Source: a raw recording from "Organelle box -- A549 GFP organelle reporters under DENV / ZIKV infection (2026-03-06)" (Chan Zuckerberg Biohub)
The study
Live A549 human lung adenocarcinoma cells, each well carrying one GFP-tagged organelle marker, were imaged in 3D every 6 hours on a spinning-disk confocal, in two uninfected wells, one Dengue-infected well and one Zika-infected well per marker.

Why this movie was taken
It is one uninfected control field (well B3) among 17 control fields, 9 Dengue fields and 9 Zika fields with this marker, collected for comparison; it was not chosen for what it shows and may be uneventful. Left panel: GFP-tagged VPS35, a marker for retromer / endosomes, as the archive's maximum projection, which may not span the whole cell depth. Right panel: label-free phase of the same field, one plane. Both are grey; 0.353 µm per pixel. There are only 4 frames, at 0, 6, 12 and 18 h after the first; cells can move, divide or detach unseen between them. Fluorescence is reduced in size, shown with gamma 0.7 and fixed contrast, and the brightest parts can saturate. Bleaching, drift and focus are uncorrected. No nuclear or membrane channel is shown.

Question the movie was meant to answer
Without added virus, how do the VPS35-GFP signal and the cells look over 18 h, and what, if anything, changes?

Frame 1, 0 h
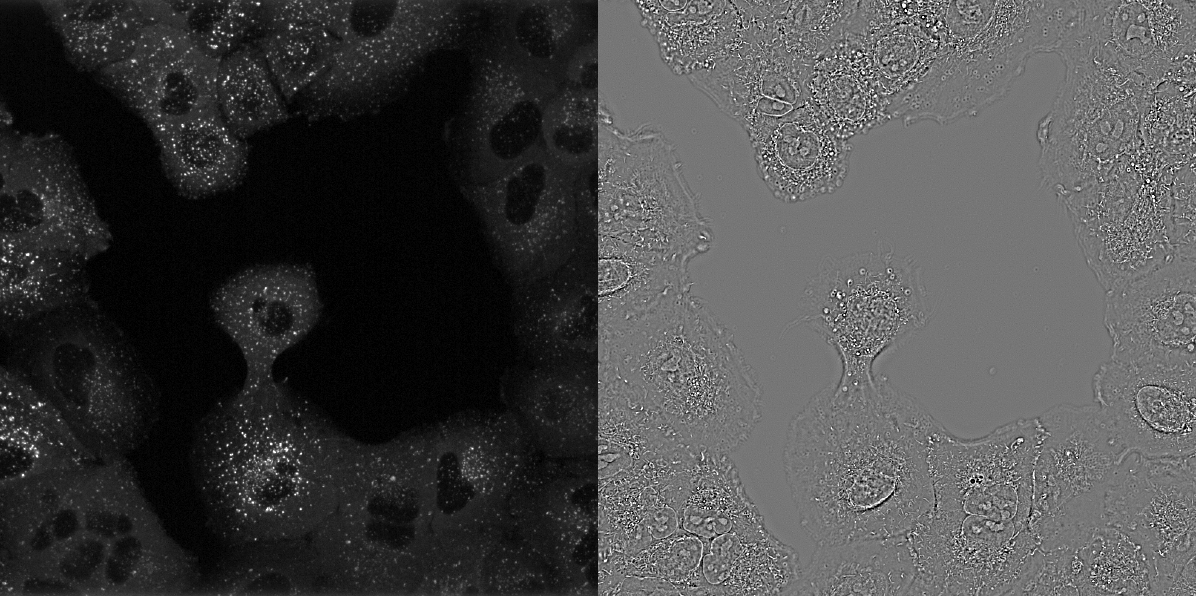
Retromer sorts cargo in these A549 cells. VPS35 is the scaffold of the VPS26-VPS35-VPS29 trimer, which other work shows being recruited to endosomes by Rab7a and SNX3, to return receptors to the Golgi or plasma membrane (PMC6031384) before they reach lysosomes. Both pools appear here: discrete VPS35 puncta mark retromer-bearing endosomes, while a diffuse haze, probably cytosolic complex, fills the cytoplasm and largely spares the nuclei. With no virus added, this field gives the baseline against which Dengue and Zika effects can be judged.

The cells are spread and adherent, forming epithelial sheets around an open space of about a third of the field, with thin lamellar margins in phase that could advance into it. Endosomes crowd near the nucleus in the large cell below the gap, as expected if dynein, which retromer's sorting nexins can engage (PMC2714578), carries them inward, but lie scattered in others. Puncta brightness varies between neighbours, probably reflecting tag expression, endosome load or cell height within the projection. One cell body extends into the gap, joined by a puncta-containing neck to the large cell; this may be a migrating cell's tail or a persistent cytoplasmic bridge after division. At lower left, the VPS35 haze alone suggests one cell with many nuclei, but phase shows separate, partly lobed nuclei with granular cytoplasm on their outer sides. Tightly packed cells fit this better than one multinucleate cell.

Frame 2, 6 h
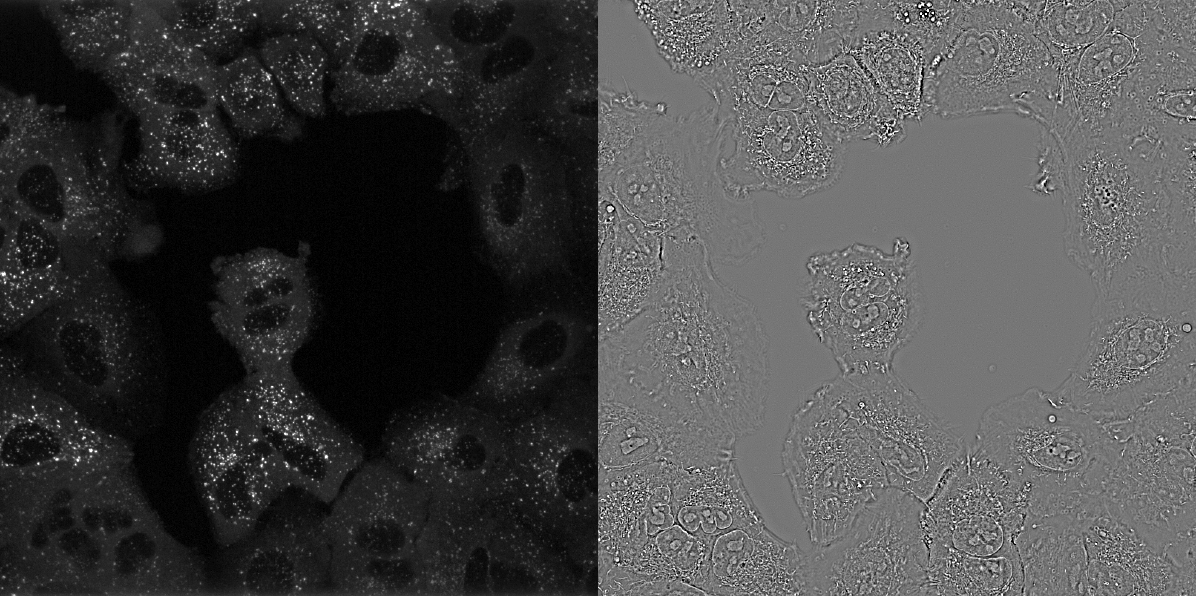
The uninfected cells keep growing and moving while retromer stays on endosomes. Below the gap, the large cell that had one nucleus now appears as two cells, with two nuclei and a boundary between them in phase. It probably divided between frames, although a neighbour moving in is possible. Each carries its own crowd of bright VPS35 puncta on the outer or upper side of its nucleus, leaving puncta-poor cytoplasm opposite. This fits endosomes being shared out in mitosis and then gathering again beside each daughter's nucleus.

The cell in the gap, which showed one main nuclear void before, now holds two nuclei in phase, one of them lobed, with VPS35 puncta crowded on the two far sides. Its nucleus has probably divided too, though no boundary is visible between the halves, so completed division and failed cytokinesis both remain open. Its neck is shorter and broader, and puncta brightness changes abruptly at the base, which favours two adjoining cells over an open bridge.

On the left, cells extend a thin, puncta-poor lamella and meet the upper cluster, probably through actin-driven spreading. On the other side, cells fill the upper right corner of the gap while the margin below it hardly moves. Open space falls from about 35% to 28% of the field, most of it filled from the left.

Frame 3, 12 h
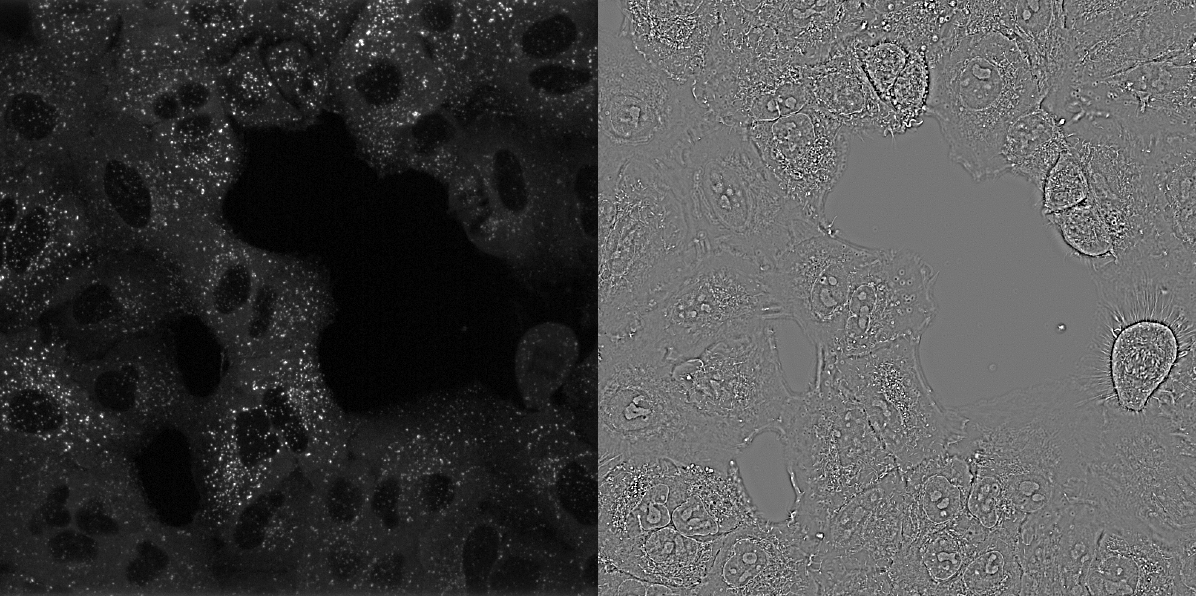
The uninfected sheet is closing its gap mainly from the left, where cells spread and joined the cell that stood in the open space. Its neck has broadened into a bridge with a cell boundary still visible across it, and two small cell-free pockets remain behind. Spreading and crawling by actin-rich lamellae probably drove this; the upper margin also advances, while the right side gains little and reopens where a cell rounds. The former gap cell's two nuclei now lie side by side, with puncta on their outer sides, so two daughters or a binucleate cell both fit.

At the upper margin, one compact cell has become two touching compact cells within much the same outline, probably a division in this interval. A similar pair sits on the right margin and may also be recent daughters.

Nearby, a spread cell has rounded up, leaving radiating retraction fibres. This suggests mitotic entry, though detachment is possible without a chromosome marker. Its VPS35 is mostly diffuse, with few bright puncta and no clear nuclear void, unlike the dark nuclei of spread cells. Nuclear envelope breakdown would explain the missing void, but cytoplasm above the nucleus could hide it, and the projection may miss endosomes in its taller body.

Elsewhere retromer keeps its punctate and cytosolic pools, with no clear sign of endosomal collapse or swelling.

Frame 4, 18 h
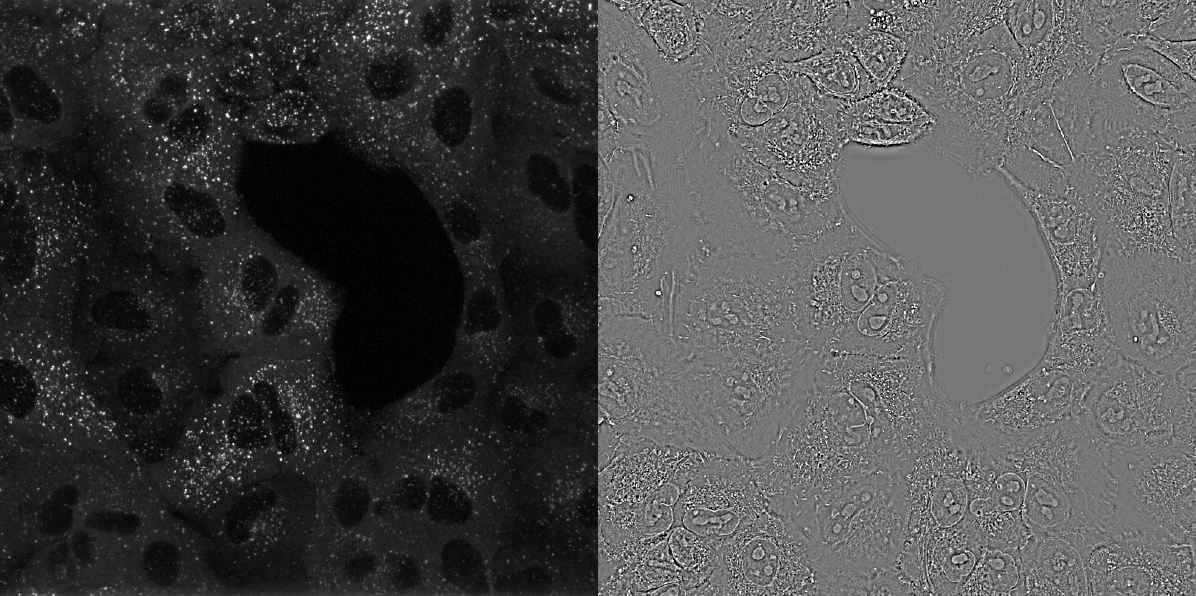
The uninfected sheet keeps closing its gap, but the advance has switched sides. The right margin moves in most, by about 15-25 µm along its middle, leaving a crescent-shaped space, while the left-hand edge gains 10 µm or less. Both cell-free pockets behind the left front have also filled, with thin, puncta-poor cytoplasm in their place, probably lamellae spreading from neighbours. The right margin is now a smooth, concave arc lined by flattened cells; tension along a shared actin cable could shape this, as epithelia elsewhere favour purse-string movement at concave edges (PMC12527913), but actin is not labelled.

The rounded cell and the compact pair on that side are no longer recognisable. Respreading, with division of the rounded cell, would fit the new flat cells there, but six unseen hours leave detachment or migration possible. Cell number probably also rises elsewhere: the upper-margin cluster has gained a compact cell, and at lower left two smaller nuclei with a line between them replace one.

The former gap cell keeps its paired nuclei, with puncta on their outer sides and no clear boundary between them, so two daughters and a binucleate cell cannot be told apart. Puncta-rich and puncta-poor cells largely keep their identities beside one another, suggesting stable differences in tag expression or endosome load. Retromer remains punctate and cytosolic, with no evident endosomal collapse or swelling over 18 h.

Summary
VPS35 scaffolds the retromer trimer, which other work shows being recruited to endosomes to sort receptors back to the Golgi or cell surface (PMC6031384). In these uninfected A549 cells it stays in both pools, as puncta and as cytoplasmic haze, with nuclei largely dark.

At 0 h, epithelial sheets surround open space covering about 35% of the field. By 6 h (28%), the large cell below the gap has become two cells, probably by division, each with its own puncta cluster beside the nucleus, and the cell in the gap has two nuclei. By 12 h (18%), left-hand cells have spread to join the gap cell, leaving two small pockets; a compact cell at the upper margin has become two, and a right-margin cell has rounded with retraction fibres, suggesting mitosis. By 18 h (10%), the pockets have filled and the right margin has advanced, leaving a crescent. Spreading and crawling, probably with added divisions, filled the space while endosomal retromer persisted.

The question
Without added virus, VPS35 stays punctate and cytosolic at 0, 6, 12 and 18 h, with no evident loss of puncta, collapse or swelling. Detected puncta stay at about 41-45 per 1000 µm² of cell, with little change in apparent size or brightness; their total rises as cells cover more of the field. They are at most slightly more evenly spread at 12 and 18 h, a trend also seen in two other control fields, which flatter cells or focus could explain. The main change is in the cells: they spread, probably divide and nearly close the gap, losing open space in every interval.

The movie answers this partly. Persistence and closure are clear, but division, endosome movement and true VPS35 abundance are not resolved by four frames and an uncorrected projection. One field cannot represent all controls or show a viral difference.

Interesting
1. The closure front switches sides, left by 12 h and right by 18 h, where the margin becomes a smooth concave arc. This could mean a change from lamellar crawling to tension along a shared actin cable, as epithelia elsewhere crawl at convex edges and use purse-string movement at concave ones (PMC12527913). The switch is clear; the mechanism is a guess. Image LifeAct every few minutes and cut the margin by laser to test for recoil.

2. The rounded cell at 12 h has mostly diffuse VPS35, few bright puncta (about 5 per 1000 µm² against 44 across the field) and no clear nuclear void. Retromer may leave endosomes in mitosis, or the projection may miss them. Confidence is low from one cell. Film full-depth stacks with a chromosome marker and a second endosomal marker.

3. The former gap cell holds two nuclei from 6 h onward, with puncta on their far sides and no visible boundary between them. Two daughters and one binucleate cell both fit. The clustered nuclei at lower left are better read as packed small cells, one of which may have divided by 18 h. Membrane and DNA labels would decide, and would show whether failed cytokinesis occurs.

